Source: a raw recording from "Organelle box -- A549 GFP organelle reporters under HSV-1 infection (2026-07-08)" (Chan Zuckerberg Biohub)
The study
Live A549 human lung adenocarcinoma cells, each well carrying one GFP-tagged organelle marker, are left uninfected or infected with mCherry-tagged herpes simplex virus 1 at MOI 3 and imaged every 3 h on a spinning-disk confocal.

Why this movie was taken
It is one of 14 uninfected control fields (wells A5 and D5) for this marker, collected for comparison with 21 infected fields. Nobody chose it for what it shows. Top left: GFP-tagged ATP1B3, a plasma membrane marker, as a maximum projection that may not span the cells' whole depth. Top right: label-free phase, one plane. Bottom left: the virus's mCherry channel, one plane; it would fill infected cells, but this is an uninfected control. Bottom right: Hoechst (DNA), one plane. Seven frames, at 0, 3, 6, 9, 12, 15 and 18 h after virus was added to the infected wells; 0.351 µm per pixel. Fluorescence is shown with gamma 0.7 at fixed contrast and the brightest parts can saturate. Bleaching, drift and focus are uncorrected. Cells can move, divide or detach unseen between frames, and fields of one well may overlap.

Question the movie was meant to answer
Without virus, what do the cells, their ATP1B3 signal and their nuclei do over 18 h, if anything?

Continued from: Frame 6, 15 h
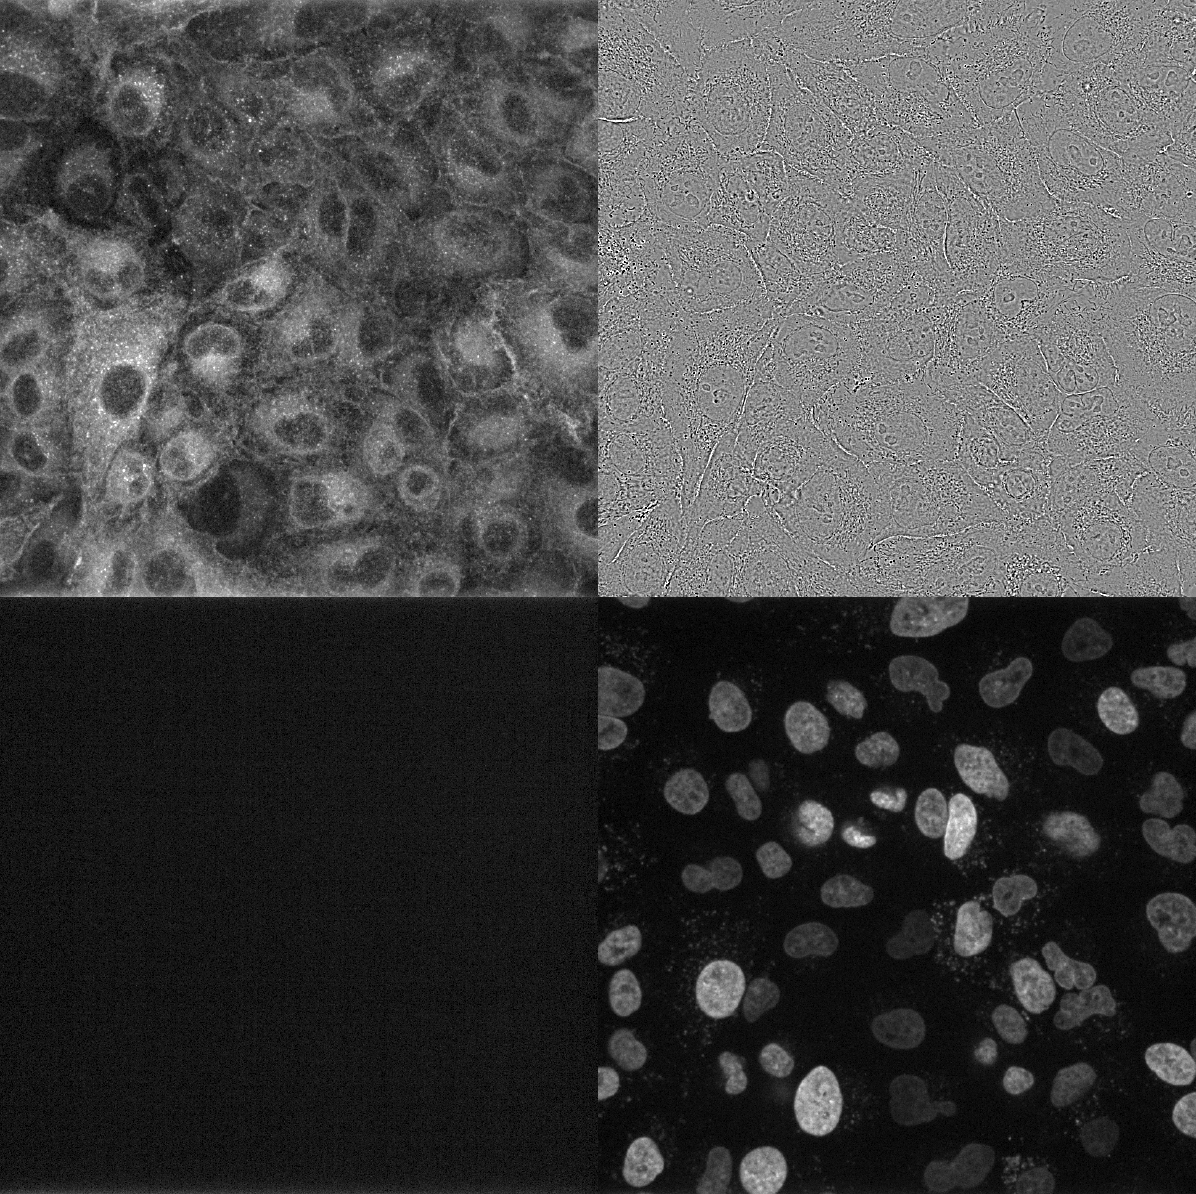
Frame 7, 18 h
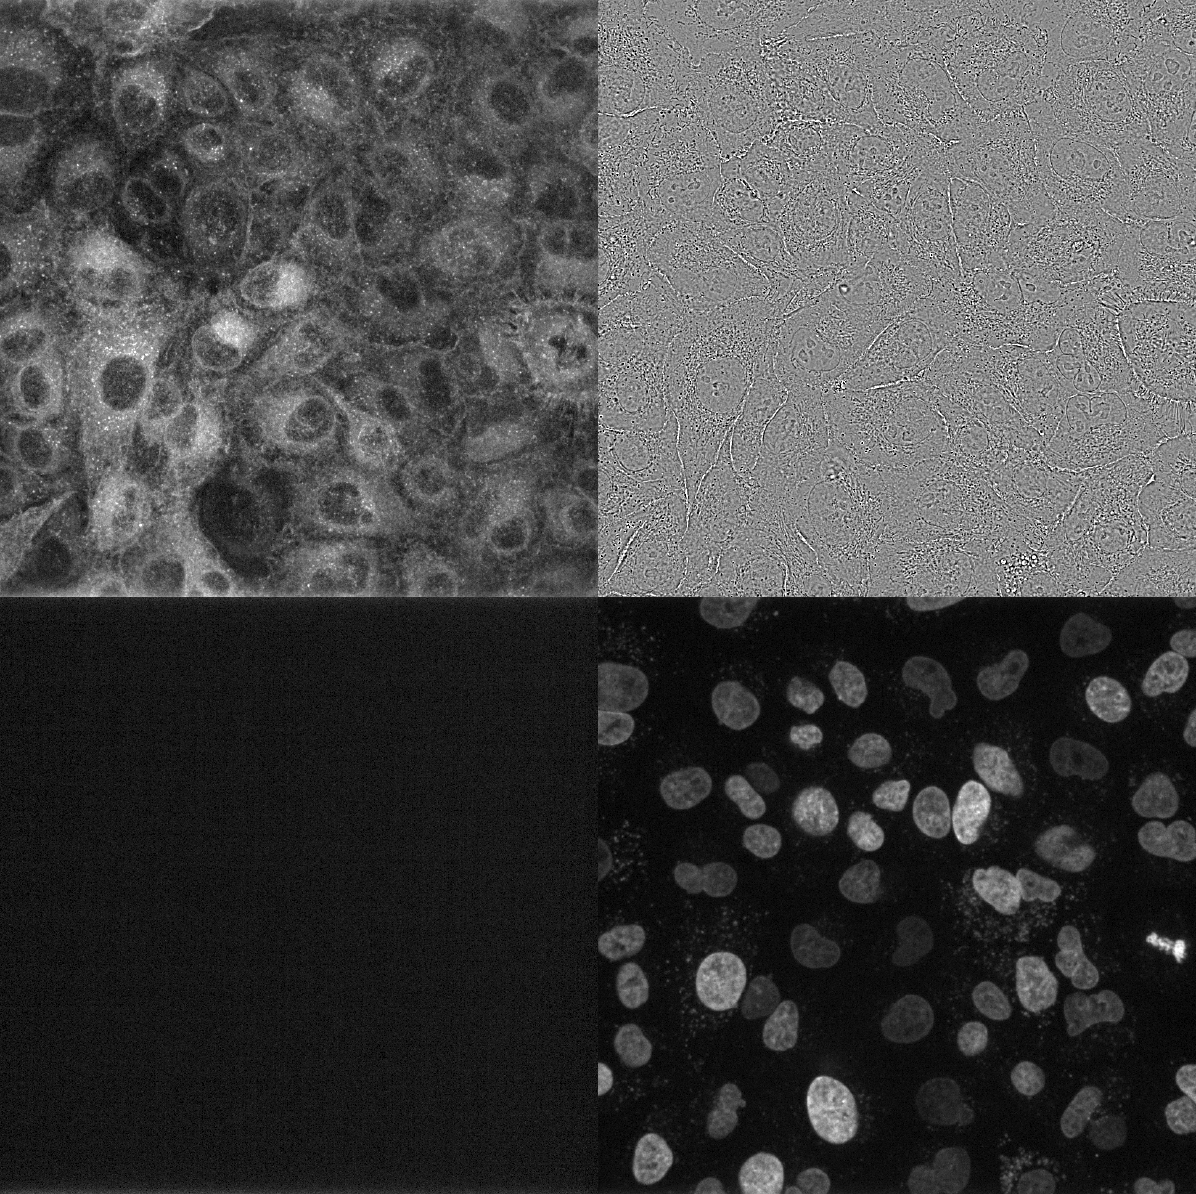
The sheet is still proliferating. At its right edge, a large notched nucleus has become a compact, ragged chromosome bar, most likely a metaphase plate, so lobing does not bar entry into mitosis. Its cell has drawn in, leaving spiky, probable retraction fibres at its border, and ATP1B3 now surrounds the chromosomes as well as marking the surface. Above the centre, one oval nucleus has been replaced by two small, still-dense nuclei in separate cells, a division probably completed within these 3 h.

The dense, curved pair near the centre has swollen and smoothed, as expected when chromatin decondenses in G1. The lobed lower-right pair remains lobed.

The two bright-ATP1B3 sisters keep their juxtanuclear pools, but in the lower cell the pool has moved from the far side of the nucleus to the side facing its sister. The Golgi–centrosome region, if that is what it marks, may have repositioned, or the nucleus turned; the away-from-sister arrangement was transient. Elsewhere ATP1B3 keeps its distribution, and mCherry remains blank: this control's main changes are division and crowding.

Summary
This adherent A549 sheet grew by spreading, migration and division, while ATP1B3-GFP, the Na⁺/K⁺-ATPase β3 subunit, kept marking contacts, edges and internal puncta. From other work, β subunits chaperone the pump to the surface (PMC8192048); the tag reports location, not activity.

Bare substrate fell from about 11% of the field at 0 h to under 1% by 15 h. From 0 to 6 h, ruffled cells advanced into it. By 9 h the left gap was covered; the lower-right corner gap hardly changed until 12 h, then closed by 15 h. Closure was not one-way: at 6 h a slit opened along an established contact beside newly divided cells, narrowed to a pinhole by 9 h and sealed by 12 h. Meanwhile mitosis added cells: prometaphase at 6 h gave probable daughters at 9 h, a clefted probable prophase at 9 h gave a lobed pair by 12 h, and a cluster of divisions between 12 and 15 h left small paired nuclei. At 18 h a metaphase plate showed that proliferation continued in the closed sheet. Visible nuclei rose from roughly 45 to 65, mostly between 12 and 15 h, although cells crossing the field edge also affect that count. Mitotic cells rounded or retracted and their daughters respread.

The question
Without virus, the cells close gaps, divide and crowd together. Nuclei cycle through condensation, division and decondensation; many are oval, but lobed and dim ones occur throughout. ATP1B3 shows no clear lasting redistribution, only local changes around mitosis and in juxtanuclear pools. Its mean signal over cells falls by about a fifth, mostly by 6 h, while local contrast barely changes; two other control fields dim similarly, so bleaching or cell spreading may explain it. No wave of rounding or death occurs; one probable remnant is present at 0 h and gone by 3 h.

The movie answers the question clearly for sheet closure (0, 6, 9, 15 h) and division (6, 9, 12, 15, 18 h), but only partly for ATP1B3: projection mixes surface and internal signal, and bleaching is uncorrected. Blank mCherry fits an uninfected well. Two other control fields, one from another well, also lose bare substrate, but 3 h gaps hide many fates.

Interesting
1. Nuclear lobing does not bar division and can arise around it. The horseshoe and kidney nuclei were replaced by pairs by 6 h, several lobed at 9 h; the nucleus clefted at 9 h was unlobed until 6 h, yet apparently gave two lobed daughters that stayed lobed to 18 h; a nucleus notched from 0 h reached probable metaphase at 18 h. Altered lamina or faulty segregation could explain this. Confidence is moderate. Test with lamin and centromere labels, imaged every few minutes.

2. ATP1B3 pools follow one division. Bright clusters flank the chromosomes at 12 h, each probable sister has a strong juxtanuclear pool at 15 and 18 h, and one pool changes sides. This could reflect Golgi or recycling-endosome repositioning. The pools are clear; their identity is a guess. Test with Golgi, Rab11 and centrosome markers in 3D.

3. Extranuclear Hoechst puncta surround some nuclei and become several-fold more numerous from 0 to 18 h, here and in two other control fields, while nuclear texture softens. They could be mitochondrial DNA, dye in lysosomes, DNA debris or mycoplasma. I am confident of the puncta and fairly confident of the rise, though a shifting focal plane could contribute. Test with mitochondrial and lysosomal markers, DNase treatment of fixed cells, mycoplasma PCR and a no-Hoechst control.

